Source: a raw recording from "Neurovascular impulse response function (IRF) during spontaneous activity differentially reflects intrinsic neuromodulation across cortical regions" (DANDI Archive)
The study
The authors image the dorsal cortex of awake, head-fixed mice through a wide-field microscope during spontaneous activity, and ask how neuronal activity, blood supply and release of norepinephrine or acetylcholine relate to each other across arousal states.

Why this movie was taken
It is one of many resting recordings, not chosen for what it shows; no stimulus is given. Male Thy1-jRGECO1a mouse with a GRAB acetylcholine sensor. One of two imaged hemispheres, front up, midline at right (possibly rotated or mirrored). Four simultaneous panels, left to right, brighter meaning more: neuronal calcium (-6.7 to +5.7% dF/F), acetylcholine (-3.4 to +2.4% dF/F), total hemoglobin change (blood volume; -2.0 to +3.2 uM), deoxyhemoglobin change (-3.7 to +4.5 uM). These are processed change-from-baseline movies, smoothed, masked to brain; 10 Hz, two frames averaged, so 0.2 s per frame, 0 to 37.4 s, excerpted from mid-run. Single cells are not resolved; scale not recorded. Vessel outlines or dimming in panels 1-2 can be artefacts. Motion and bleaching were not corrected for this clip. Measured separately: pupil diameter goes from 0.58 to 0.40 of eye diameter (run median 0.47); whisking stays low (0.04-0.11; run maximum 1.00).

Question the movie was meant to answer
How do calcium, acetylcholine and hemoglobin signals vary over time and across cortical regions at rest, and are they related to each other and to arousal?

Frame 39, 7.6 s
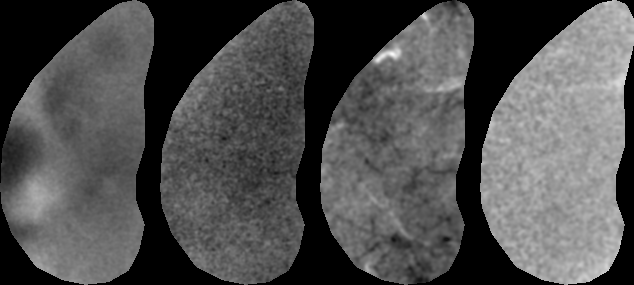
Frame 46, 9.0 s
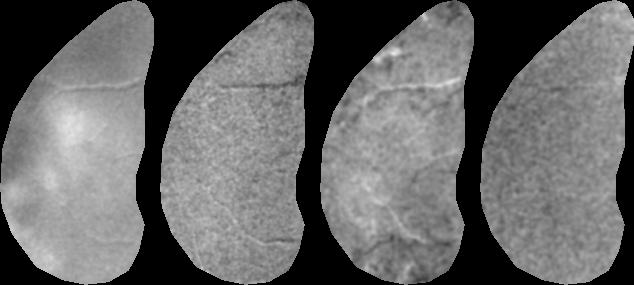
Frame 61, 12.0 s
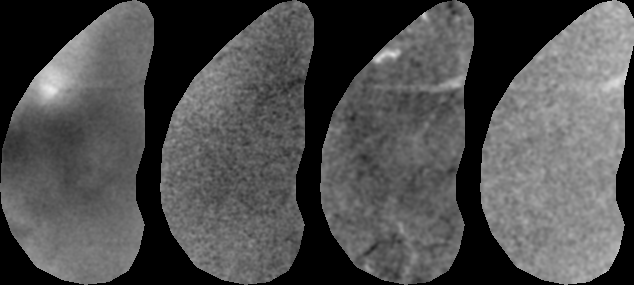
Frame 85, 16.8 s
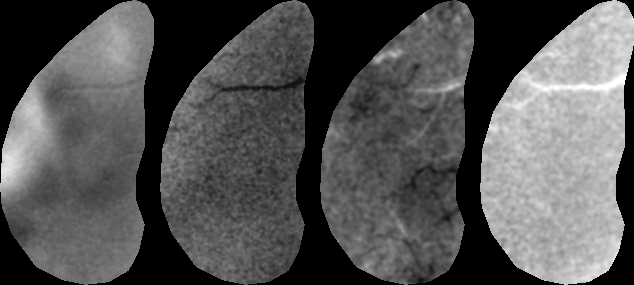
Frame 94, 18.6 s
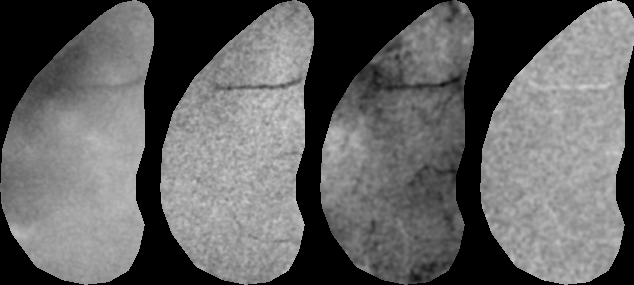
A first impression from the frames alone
Abrupt loss of venous hemoglobin clusters at the onset of broad activations, suggesting a shared movement, breath or pressure event. Seen: the anterior vein's total-hemoglobin outline turns dark, often with loss of the bright anterolateral vessel, at 3.2, 8.4, 18.6, 26.0, 27.0, 30.8 and 35.2 s. Most of these fall within about 0.4 s of a broad calcium and acetylcholine rise (3.6, 8.6, 18.6, 26.0, 27.0, 30.8, 35.4 s). The notes call these motion one at a time but do not report the repeated alignment. It is not obligatory: the 14.6 s step lacks a clear reversal, and the 10.6 s fall has no acetylcholine jump. Established: body movement and breathing can shift the brain and alter venous filling. Inference: either motion inflates the steps, or a small movement or deep breath accompanies brief arousal and transiently empties veins. The second would be a physiological link to a feature usually discarded.

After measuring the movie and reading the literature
Brief vein dimming marks some sudden cortical activations
In some resting mice, the blood signal of large veins on the brain surface drops for a fraction of a second as much of the cortex switches on, which may mean that a small body movement or pressure pulse accompanies the activation.

Untested first: without raw reflectance, a body or breathing trace, or intracranial pressure, neither the cause nor real emptying can be proved here.

What is seen: in this resting mouse, the hemoglobin signal of large surface veins drops for one or two frames at many broad cortical activations. By one rule, 7 of 10 calcium-plus-acetylcholine steps have a vein drop within 0.2 s (null 1.19), and 7 of 8 drops have a step. The change is anticorrelated at zero lag (r -0.48, no shift as extreme). The first reader's list needs correction: 14.6 s has the largest drop, and 3.2 s is a sideways shift.

It is not universal. Another mouse shows it in 10 of 12 steps; a third in 2 of 4; but the same mouse's other run in 1 of 7, a fourth mouse in 2 of 8 and a fifth in 0 of 3: 22 of 44 steps overall. Correlations are kinder to three of those movies (-0.35 to -0.56) but reversed in the fifth mouse (+0.22). So a drop often comes with a step, while a step often lacks a drop.

Blood or motion? A shift gives a dark-bright pair; eight of nine candidate events give one dark trough. Over 22 matched events, emptying fits better than defocus in all and better than shift or magnification in 18, but explains little variance (median 0.15 in the main movie), and in one mouse shift fits better. A defocus-like term also follows steps (r -0.39). The HbR:HbT ratio is a plausible 0.28 in the anterior vein but 0.15 and 0.75 elsewhere. Axial displacement thus remains a serious rival (about 33%).

The activations look genuine: parietal calcium rises 4.7-5.1% at three steps where local hemoglobin changes little, and deoxyhemoglobin falls over the next second. In 21 of 22 matched events the drop is simultaneous or one frame early, too early for ordinary neurovascular control (established knowledge). Two-frame averaging prevents finer ordering, and sequential colours could let motion distort hemoglobin.

Inference (about 55%): a twitch or strained breath briefly changes pressure and reduces vein blood as some arousals begin. Slightly higher whisking in dip bins agrees, at the weakest testable level.

The record does not mention it; the paper was not found. The nearest work shows early hemoglobin loss in draining and meningeal veins at locomotion onset (PMC11931294). What may be new is coincidence with calcium and acetylcholine steps at low-whisking rest. Decisive: registered 10 Hz reflectance with accelerometer, EMG and intracranial pressure.

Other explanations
1) Axial displacement or tilt of brain or head that changes optical vein contrast without moving blood: about 33%. For: frame-long duration, defocus-like term follows steps, variable HbR:HbT ratio, strongest near the curved front. Against: no opposite-signed flanks; emptying beats defocus in 22 of 22 events. A movement would still be the trigger.
2) In-plane shift or magnification: about 6%. Against in the main movie: dx r -0.05, dy r +0.09, low-displacement half r -0.63. For: explains 3.2 s and fits better in 4 of 22 events, including one of two in rec_16123988.
3) Fluorescence leak or hemoglobin correction making the steps: about 2%. HbT maps do not resemble positive calcium maps (r -0.05 to 0.18; against acetylcholine -0.45 to 0.10); at 14.6, 18.6 and 30.8 s parietal calcium rises 4.7-5.1% while HbT changes -0.3 to -0.8 uM; HbR then falls as after true activity.
4) Neurogenic or acetylcholine-driven vasoconstriction: about 3%; lag zero or negative, recovery by 0.4 s.
5) Chance: under 1% for the coincidence in the main movie and rec_16123993; not excluded for event counts in the others.
Twitch, deep breath and abdominal strain cannot be told apart.

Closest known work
Nearest: PMC11931294 (opened), Eyre et al. 2025: same - fast early HbT decrease in large draining and meningeal veins, before pial HbT rises, magnitude independent of locomotion size. Its discussion says kilohertz two-photon work saw sharp vein constrictions not related to behaviour. Differs - 2343 treadmill-locomotion events, small somatosensory window, no calcium or acetylcholine. What is left as new: frame-scale vein dips at low-whisking rest, coincident with calcium and acetylcholine steps.
PMC4181491 (opened), Gao and Drew: dural vessels constrict during locomotion while pial vessels dilate; differs as above.
PMC8802326 (opened): review stating that twitches drive hemodynamic signals and raise intracranial pressure; no vein-to-calcium timing in the passages read.
PMC6893036 (opened in part): locomotion and breathing change cortical oxygenation; no fast vein loss in the passages read, although Eyre et al. say one of its maps resembles theirs.
PMC7758068 (opened in part): arousal-state and sleep hemodynamics; slower.

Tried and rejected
Rigid in-plane motion as the main cause (displacement terms do not follow the steps in the main movie; explains 3.2 s). Fluorescence leak into hemoglobin (maps differ). Counting 10.6 s: hemisphere-wide HbT drop with only a calcium rise and a weak template score (0.46). The slow dark/bright cycle of vein HbR is the delayed oxygenation response and is separate. My first summary called the repeat clear in 3 of 5 movies from correlations; the event count in a check supports only rec_16123993 firmly, so that claim was withdrawn. rec_16123999 kept as a negative: none of 3 steps has a drop and no large dips occur by the template measure; its window or sensitivity may differ. The search quota ran out before a paper on abdomen- or breathing-driven brain motion was found.
Processing: two-frame averaging blurs timing to 0.2 s and could hide sub-frame order; smoothing widens vessels; the colours are taken in sequence (PMC11177117 for a similar system), so motion between colours could distort HbT and HbR. 4-10% of vein pixels in the movies with matched drops reach the display floor at drops, which understates dips rather than making them. Clips come from the half of each run where pupil varies most, so rates do not describe rest in general. Averaging alone would not lock vein drops to steps, but motion before averaging could.

